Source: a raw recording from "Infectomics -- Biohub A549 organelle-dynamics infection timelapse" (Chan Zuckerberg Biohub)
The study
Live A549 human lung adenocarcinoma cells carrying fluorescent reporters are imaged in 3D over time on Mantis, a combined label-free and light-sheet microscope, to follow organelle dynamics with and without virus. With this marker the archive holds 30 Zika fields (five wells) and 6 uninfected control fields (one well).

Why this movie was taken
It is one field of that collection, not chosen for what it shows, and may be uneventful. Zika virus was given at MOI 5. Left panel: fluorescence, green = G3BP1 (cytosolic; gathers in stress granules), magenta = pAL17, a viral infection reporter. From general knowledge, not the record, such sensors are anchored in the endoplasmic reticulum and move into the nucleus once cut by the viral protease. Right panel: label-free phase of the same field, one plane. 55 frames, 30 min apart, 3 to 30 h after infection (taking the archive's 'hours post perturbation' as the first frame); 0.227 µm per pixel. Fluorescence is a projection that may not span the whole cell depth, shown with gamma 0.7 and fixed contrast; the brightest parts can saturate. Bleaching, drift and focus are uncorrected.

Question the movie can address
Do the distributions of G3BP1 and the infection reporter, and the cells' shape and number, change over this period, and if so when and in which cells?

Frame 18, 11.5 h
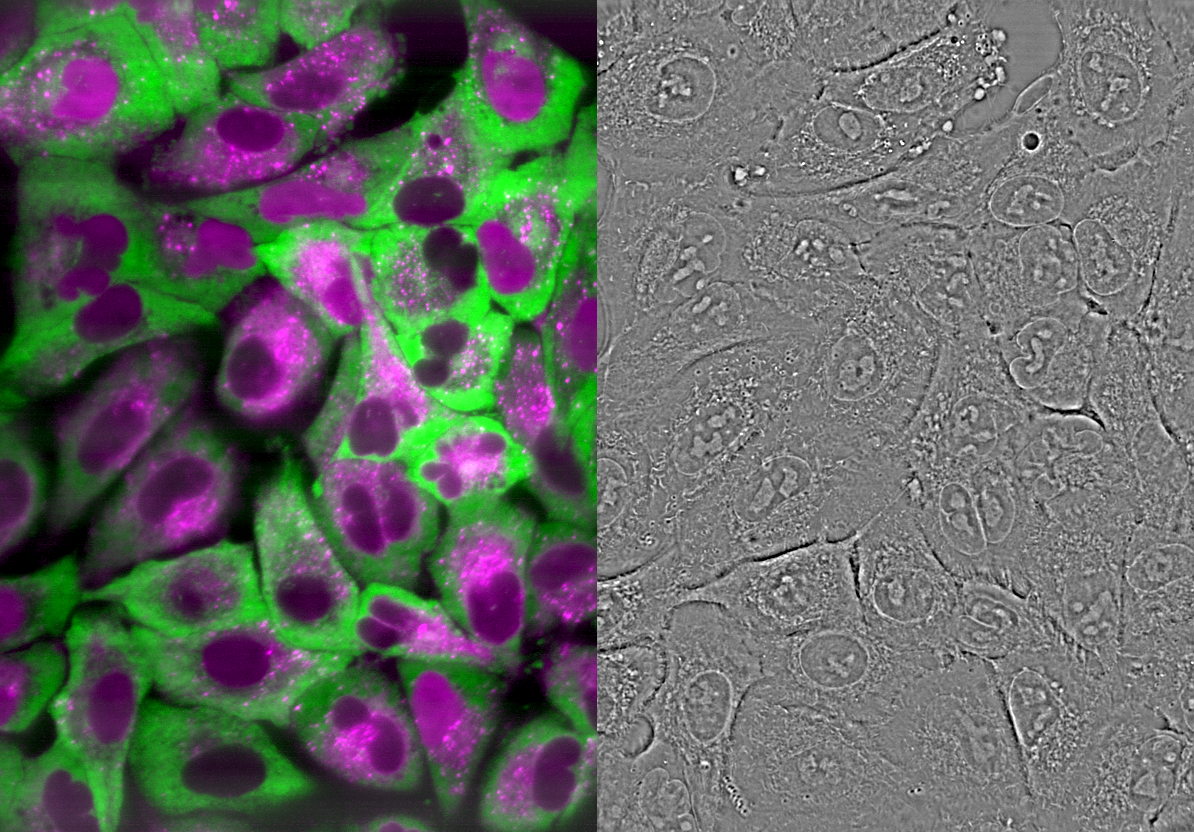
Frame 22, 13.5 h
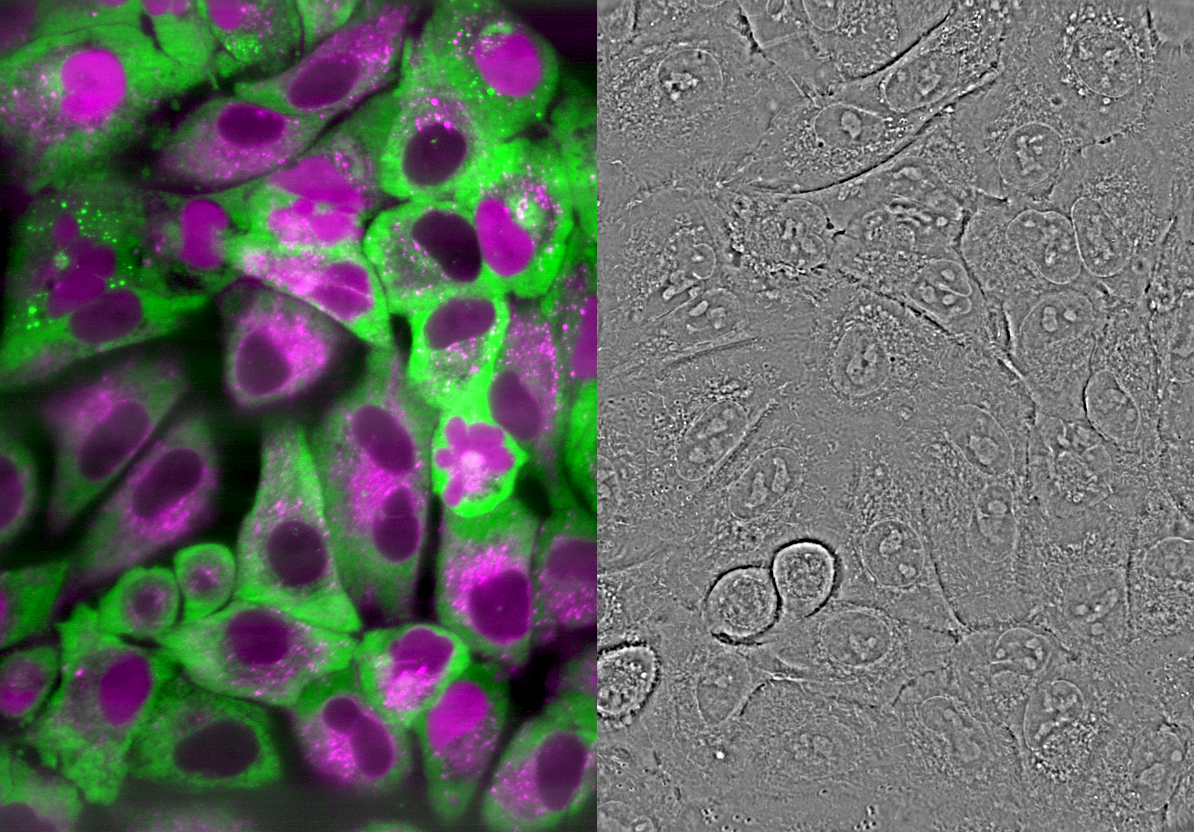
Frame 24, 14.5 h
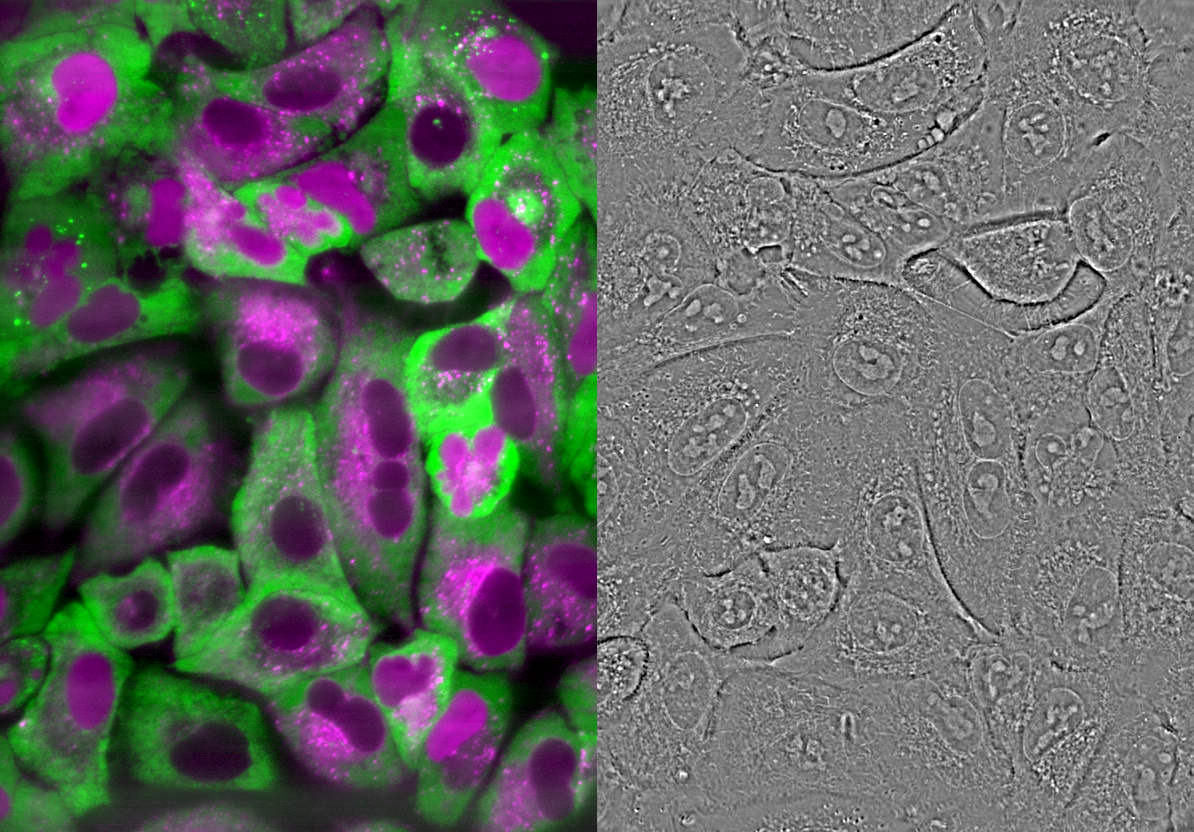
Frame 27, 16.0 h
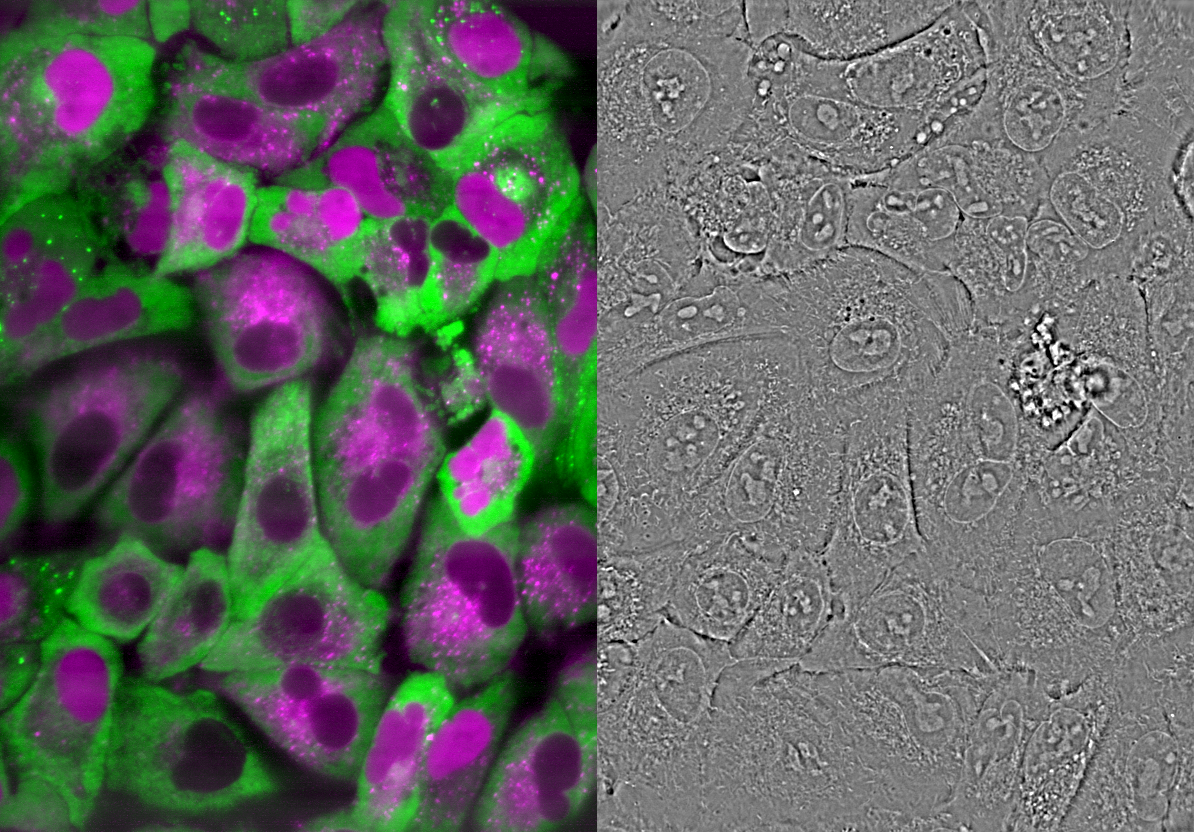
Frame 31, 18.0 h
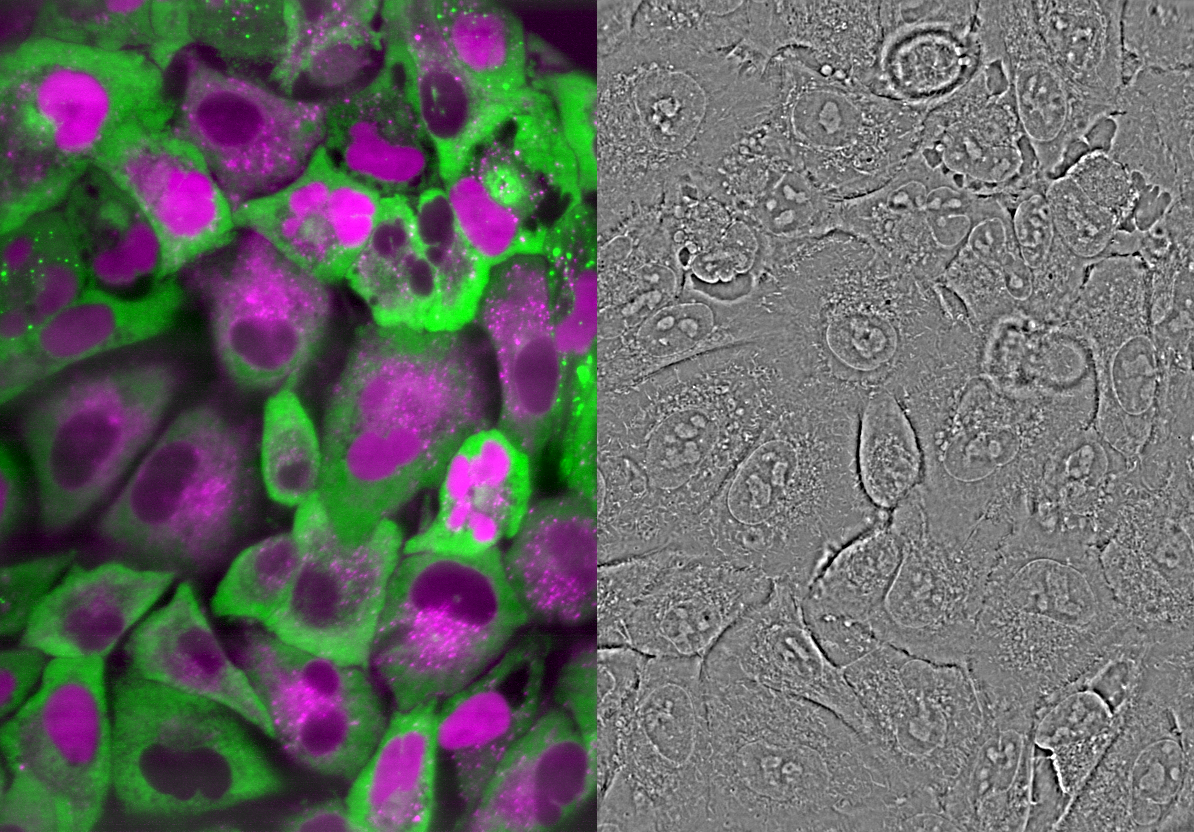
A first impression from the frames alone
A large, persistent, ring-like G3BP1 body grows in a pocket of the nucleus, separate from the stress granules. Seen: a faint G3BP1 ring lies against a pAL17-filled nucleus by 11.5 h, brightens over about 18 h and ends as one of the brightest G3BP1 objects. It is single, far larger than the scattered granules, and forms in a cell whose other G3BP1 stays mostly diffuse. At least two other pAL17-rich cells develop similar bodies hours later. Established: Zika gathers ER beside the nucleus, and G3BP1 has been found in its replication complexes. Inference: host G3BP1 may be progressively captured by a viral replication compartment, which would compete with granule formation and could delay it in this cell. A Golgi or centrosome cluster, an aggresome, or simply thick cytoplasm in a nuclear dent are alternatives.

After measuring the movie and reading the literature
Stress-granule protein fills a pocket beside infected nuclei
In a Zika-exposed lung cell whose infection reporter had entered the nucleus, the stress-granule protein G3BP1 built up over hours into one large body in a dent of the nucleus; similar bodies were seen in all four other Zika wells opened and not in the single uninfected field opened, but whether they are the virus's replication compartment was not tested.

First, the limits. No viral, ER or centrosome stain and no 3D stack exist here, so what the body is made of is untested. Only one cell was measured through time, and only one control field was opened.

Zika multiplies on endoplasmic reticulum that gathers beside the nucleus, and G3BP1, the protein that seeds stress granules, has been found at its replication sites in fixed cells. Is the large green body real, does it repeat, and does it fit?

It is real. At 11-11.5 h the index cell's nucleus already holds the infection reporter, while the pocket beside it has the same G3BP1 as the cell's own cytoplasm. G3BP1 in the pocket then rises to 1.5-2 times cytoplasm at 14-16 h and at least 2 times from 20.5 h. Clipping hides the later course, and part of the later ratio is falling cytoplasm. The body is about 9 um across with a small dim centre and lasts to 30 h. Reporter in the pocket falls meanwhile, so this is not bleed-through. Large empty spaces open mainly after 18 h.

Could projection make it? Not easily: it is well above its own cytoplasm, and lobed control nuclei have no such bodies. The check on rounding mitotic cells was weak: one of three dimmed clearly, one barely changed, one was mixed. The 3D data should settle it.

It repeats in 4 of 4 other Zika fields. Unblinded vetting gave about 25 bodies in five Zika fields and 0 of 15 candidates in the control. Raw detector counts did not separate control from Zika. About five bodies look like clumps of puncta, and one lies beside a nucleus without evident reporter. Persistence is not general: a C5 body and a C6 body faded within ten frames. At least two C6 cells show, by eye, a grey pocket turning green in a nuclear cleft.

The best explanation, about 65%, is G3BP1 loading into the viral replication compartment, because published Zika compartments grow and converge beside the nucleus over hours. A centrosomal or aggresome-like body, about 20%, is the main rival, favoured by the dim centre.

Competition with granules is not supported as a rule: both occur together in several cells, and in one C6 cell granules came first.

No paper accompanies the record. G3BP1 at Zika replication sites, and TIAR at perinuclear viral RNA, are published. What is left as new is the live timing, measured in one cell: a pocket first, G3BP1 over hours afterwards.

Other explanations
1. Centrosome- or Golgi-centred aggresome or other stress body, secondary to infection: about 20%. For: dim central pore, juxtanuclear place, organelle exclusion, gradual compaction, body beside a reporter-negative nucleus. Against: starts before visible vacuolation and at cytoplasmic level. It may coexist with a replication compartment.
2. Thick cytoplasm in a dent, or projection: about 8%. Against: index body 2-3 times its own cytoplasm; lobed control nuclei hold pockets without such bodies. The mitotic-rounding check is weak: of 3 cells, 1 clearly dimmed (C, 0.22-0.37 to 0.13-0.14), 1 hardly changed (A, 0.15 to 0.10-0.13) and 1 was mixed because sampling points were uneven (B, 0.06-0.39 to 0.23-0.26). Rounded cells may also leave the imaged depth.
3. Merged stress granule: about 7%. Against in the index cell: not assembled from visible puncta. About 5 of 25 other bodies are punctate, so a mixed class exists.
4. Bleed-through: <2%; the channels move in opposite directions.

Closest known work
NEAREST: PMC6613768 (opened, passages): Zika, fixed Huh7, 1 day, MOI 5; G3BP1 colocalises strongly with dsRNA, partly with NS5, and is in replication-complex fractions (Fig. 5; figure not seen). Differs: fixed, no time course, no single large body in a nuclear cleft in the passages read. Left as new: only the live timing and shape.
PMC10754076 (opened, passages): live ER imaging of Zika in HeLa from 16 h at 2 h intervals; compartments grow, merge and converge beside the nucleus. Differs: ER marker; my search for G3BP in its text returned nothing.
PMC5531678 (opened, passages): Zika moves TIAR, another granule protein, to perinuclear RNA/NS1 sites; cites JEV capsid/Caprin-1 sequestering G3BP1 and USP10 perinuclearly with impaired granules. Differs: fixed; for Zika a different protein.
PMC10830107 (opened, passages): A549, granules in 10% of Zika-infected cells at 24 h. Differs: concerns granules.
PMC9640912 (not opened, abstract): protease-cleaved live reporter with ER changes in dengue. PMC10766649 and PMC5915449 (not opened, abstracts): cytoskeleton and replication organelles; perinuclear Zika factory.

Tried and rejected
The blob detector was too permissive: 109 tracks in the main movie, mostly cytoplasmic wedges. At the strictest threshold it still gave 15 in the control against 12, 25, 25, 10, 27 in main, C5, C6, D5, B5, so raw counts do not separate control from Zika (D5 and main are lower than control). Only visual vetting does, and it was unblinded. The index track before 11 h, the core/ring ratio (inflated by vacuoles), any late growth rate (clipping) and nuclear-reporter values before 9.5 h (mask identity) were rejected. Mitotic rounding is kept only as weak evidence. Competition with granules was rejected as a rule.

